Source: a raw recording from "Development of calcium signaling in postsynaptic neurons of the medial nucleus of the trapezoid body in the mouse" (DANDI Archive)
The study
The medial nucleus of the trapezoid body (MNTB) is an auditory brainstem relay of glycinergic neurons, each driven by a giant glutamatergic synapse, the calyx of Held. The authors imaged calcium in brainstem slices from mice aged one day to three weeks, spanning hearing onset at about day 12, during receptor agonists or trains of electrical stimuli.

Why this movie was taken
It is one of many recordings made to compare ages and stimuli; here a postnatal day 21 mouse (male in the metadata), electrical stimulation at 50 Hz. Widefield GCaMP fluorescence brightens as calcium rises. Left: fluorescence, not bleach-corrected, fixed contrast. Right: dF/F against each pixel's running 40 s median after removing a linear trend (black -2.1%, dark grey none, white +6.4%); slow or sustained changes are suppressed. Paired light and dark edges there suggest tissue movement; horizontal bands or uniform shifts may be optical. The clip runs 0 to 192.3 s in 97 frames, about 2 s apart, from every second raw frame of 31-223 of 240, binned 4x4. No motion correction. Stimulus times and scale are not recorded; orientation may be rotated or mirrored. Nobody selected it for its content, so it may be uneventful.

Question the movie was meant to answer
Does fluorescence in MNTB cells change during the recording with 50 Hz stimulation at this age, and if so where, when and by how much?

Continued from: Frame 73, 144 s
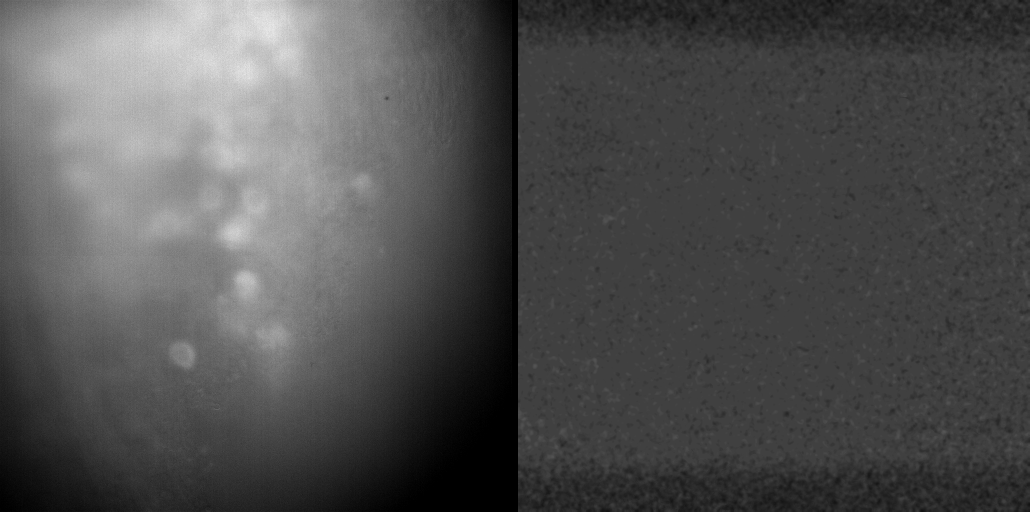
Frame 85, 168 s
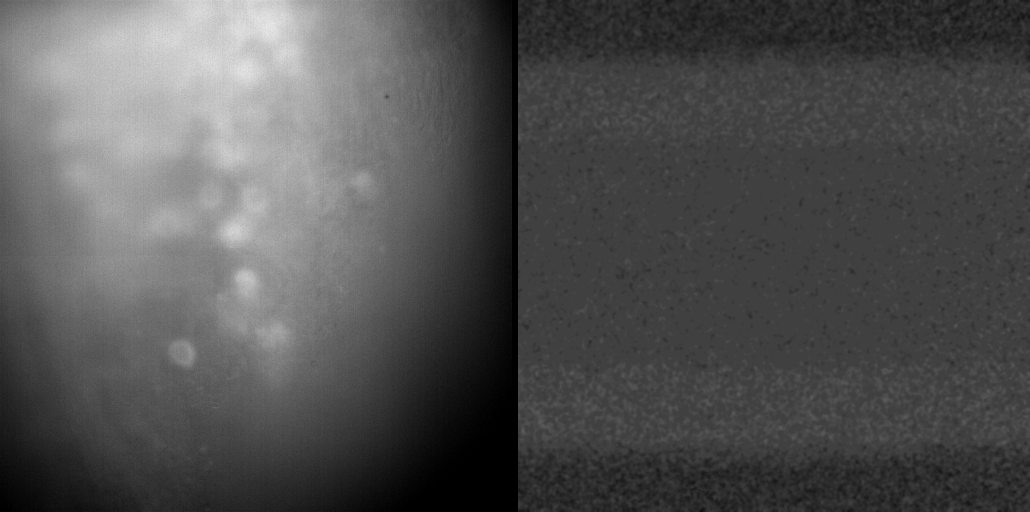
The MNTB neurons show no soma-specific calcium rise over another 24 s. No soma fills in as a rounded patch. Raw brightness does climb by about 2%, but cells and the tissue between them share it and the column somata do not gain on their surroundings, so illumination or depth is likelier than calcium.

Small movements account for what does change. The slice is creeping back toward the column's upper end, by about a fifteenth of a soma's width over the interval, with small jerks. At 148 s the lower margins of the isolated neuron and a bright mid-column neuron turn faintly pale where they had been flecked dark at 144 s. At 156 s the isolated neuron is faintly pale on one flank and dark on the other, just as the tissue jerks sideways. Calcium entering or leaving a soma should not swap edges like this. These traces barely exceed the grain and are gone by 168 s.

The field-wide darkening at 164 s and the bands at 168 s cross cells and empty tissue alike, so they are optical, although they could mask a small response in the outer cells. Effective buffering or clearance and absent calyx drive both remain possible.

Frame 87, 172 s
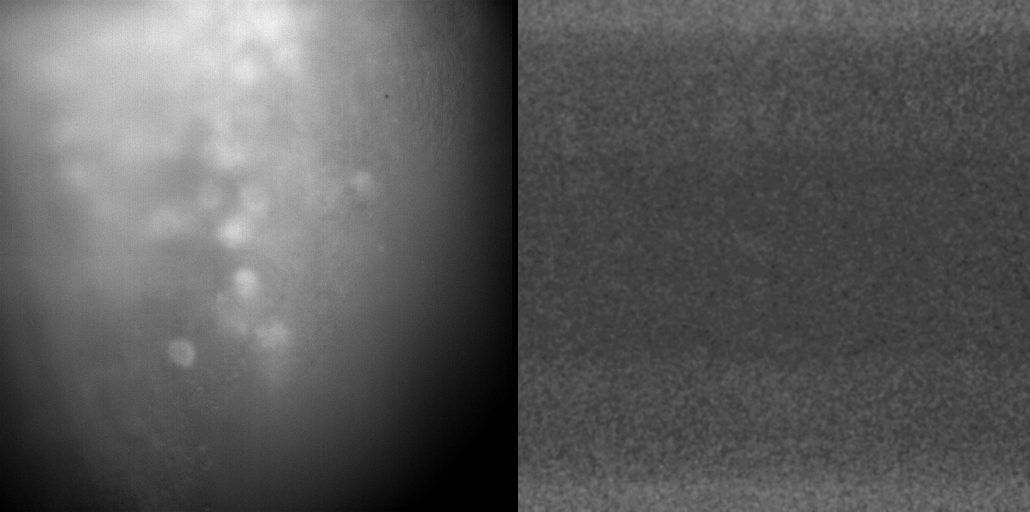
The MNTB neurons show no calcium rise over these four seconds: no soma fills in as a rounded patch, and the isolated neuron, the lower column cells and the outlying cell stay level with the tissue around them. The two ends of the field swing from below to above baseline by 170-172 s across cells and empty tissue alike, so this is optical rather than recruitment of the outer cells, though it could hide a small response in the uppermost somata.

The one local trace is a faint pale streak at 172 s along the lower margin of the bright mid-column neuron. Calcium entering during calyx-driven spikes should brighten more of the soma, and this margin has already flickered dark and pale, so a slight shift is likelier. It barely exceeds the grain and appears in only one sample. Quiet cells here still cannot separate fast calcium handling from absent drive.

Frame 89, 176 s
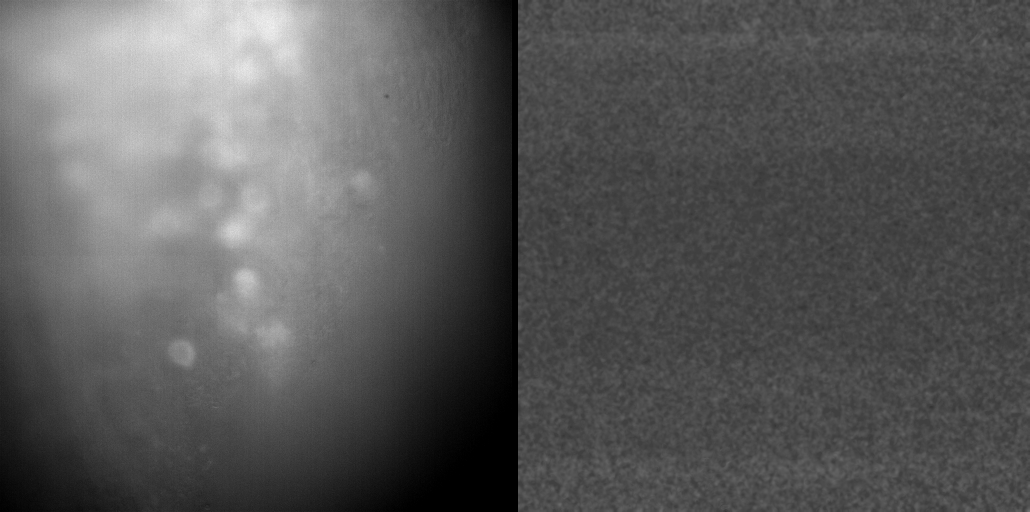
The MNTB neurons stay quiet: no soma fills in as a rounded pale patch, and raw brightness shows no shared climb. The faint streak at the lower margin of the bright mid-column neuron is barely traceable at 174 s and gone by 176 s, as expected of a slight shift or noise rather than calcium that had to be pumped out of a whole soma.

The severe dimming of both ends at 174 s crosses cells and empty tissue alike, so it is optical. It hides the uppermost somata and reaches the level of the isolated neuron for that sample, but both can be read again at 176 s. Beside the uppermost somata a small pale fleck then lies within a residual optical band. It barely exceeds the grain and appears once, so it is not evidence of calcium entry.

A large, slow-clearing load that began during the masked sample should still have been visible at 176 s; a smaller or faster one could have been missed.

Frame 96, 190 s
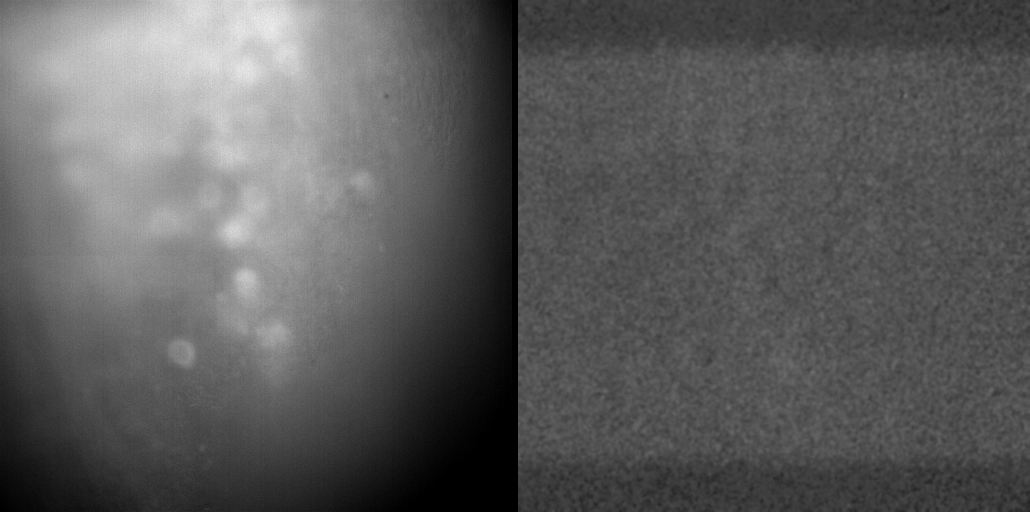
The MNTB neurons still give no convincing calcium rise, and the slice moves slightly again. At 184 s faint pale arcs mark the upper margins of the isolated neuron and several mid-column somata. By 188 s the isolated neuron is instead pale on the flank away from the column and dark on the flank facing it, and the bright lower-column neuron has a dark fleck on that same side. Calcium entering through channels across a soma would not produce edges that change direction within 4 s; small sideways displacements would. These traces have nearly gone by 190 s, leaving a faint dark fleck at the isolated neuron.

The changing bands at both ends and the paler middle at 190 s span cells and empty tissue, so they are optical.

Near the end of the clip, raw brightness shows no shared climb. Any calcium added by calyx-driven spikes was therefore too small, brief or local to separate from movement and optical flicker, or these cells were not effectively driven.

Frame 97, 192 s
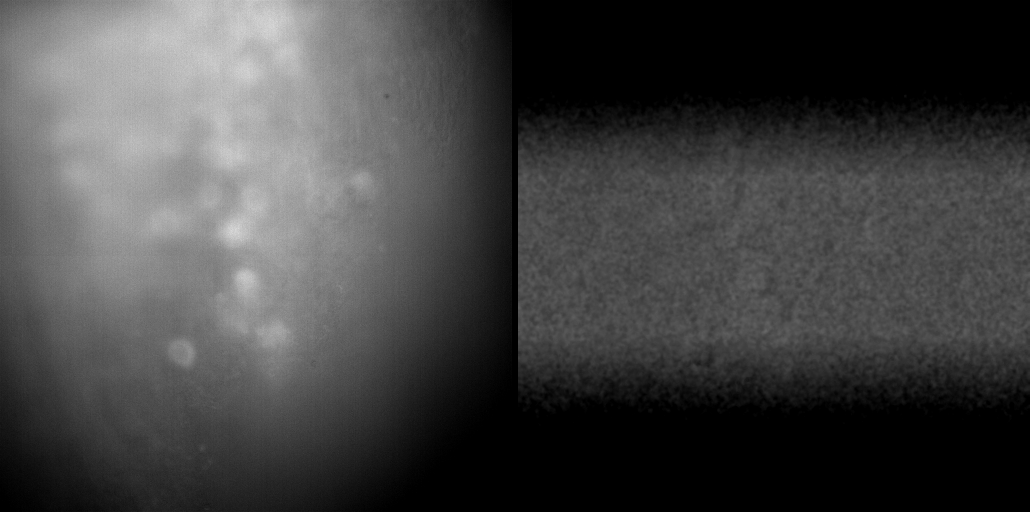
The column's MNTB neurons end the clip without a calcium rise. The readable mid-column somata stay near their running baselines, and none fills in as a rounded patch. The bright lower-column neuron is at most marginally paler on one flank with a dark fleck on the other, a pairing that fits a residual sideways shift better than calcium entering the soma. The severe dimming of both ends crosses cells and empty tissue alike, so it is optical; it hides the uppermost somata and reaches the isolated neuron.

Across the recording, no column-wide response appeared. The lasting changes were elsewhere: two neighbouring blurred cells in the hazy tissue stepped up at 76-80 s and 90-96 s and are still bright now. Brief calyx-driven spikes would not leave cells bright for 100 s, so lasting calcium elevation or a change of depth as the slice slipped is likelier. In the column, mature neurons that buffer and extrude calcium quickly could look this quiet at 50 Hz, but so could neurons whose calyces were never effectively driven. With stimulus times unknown and every second frame omitted, this movie cannot separate them; it argues mainly against a large, slow-clearing rise shared by the readable cells.

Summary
Each MNTB principal neuron is normally driven by one calyx of Held. Calcium that enters during its spikes is buffered, then pumped out or taken up by organelles, and GCaMP reports the balance. The somata formed a loose column beside hazy, probably deeper cells, with one isolated neuron near its lower end.

The column cells never lit up together. The isolated neuron gained about 2.4% against neighbouring tissue over the first 30 s or so, then levelled off. A hazy cell stepped up by about 3% at 76-80 s, and a neighbour by about 5% at 90-96 s; both stayed bright to the end. The slice began moving at about 76 s and by 96 s had slipped about a sixth of a soma's width toward the column's lower end, with visible defocus. Focus at the isolated neuron largely recovered by 124 s, but the tissue kept creeping back until late in the clip. Cells and tissue dimmed together until about 138 s, then partly recovered. Broad bands crossed cells and empty tissue alike, so they were optical.

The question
Partly answered. Fluorescence changed in single cells, but no response to stimulation could be identified. The column somata showed no brief filled rise; apart from the slip, none gained more than about 0.5% on its surroundings within a few seconds. In a P14 recording of this dataset at 100 Hz, by contrast, many somata filled together, some by about 10%, and mostly faded within about 10 s. A response of that kind is absent here. The lasting steps in the two hazy cells began with the movement, so calcium and a change of depth cannot be fully separated.

Optical bands hid outer cells at times, the running median made lasting steps look like brief patches, and omitted frames could contain brief events. Without stimulus times, rapid calcium handling cannot be separated from ineffective drive.

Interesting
1. The two hazy cells stayed bright for about 100 s, even after the isolated neuron regained focus. Lasting calcium elevation in strained or injured cells is possible: in neonatal cortical slices, calcium-loaded, GCaMP-filled neurons accompany slicing trauma and take no part in evoked activity (PMC11232372). Confidence is low to moderate, since a tilt could bring deeper cells nearer focus. Repeated focal stacks with a calcium-insensitive dye and propidium iodide would test it.

2. The isolated neuron's slow climb filled its soma without changing its edge and was not shared by the column, so it was probably not focus or lamp drift. It could be a small step to higher resting calcium or the sensor settling under light; confidence is moderate that the change is in the cell, low on its cause. A reference dye and a longer baseline before and after switching on the light would test it.

3. Resting brightness differs between somata, and the isolated neuron still has a slightly dimmer centre at the end. Sensor exclusion from the nucleus is likely and would argue against the nuclear accumulation linked in other work to GCaMP's side-effects (PMC5904127); confidence is moderate. Whether brightness reflects calcium, expression or depth is unknown. Confocal sections with a nuclear stain would test exclusion; lifetime or ratiometric calcium imaging would test resting calcium.

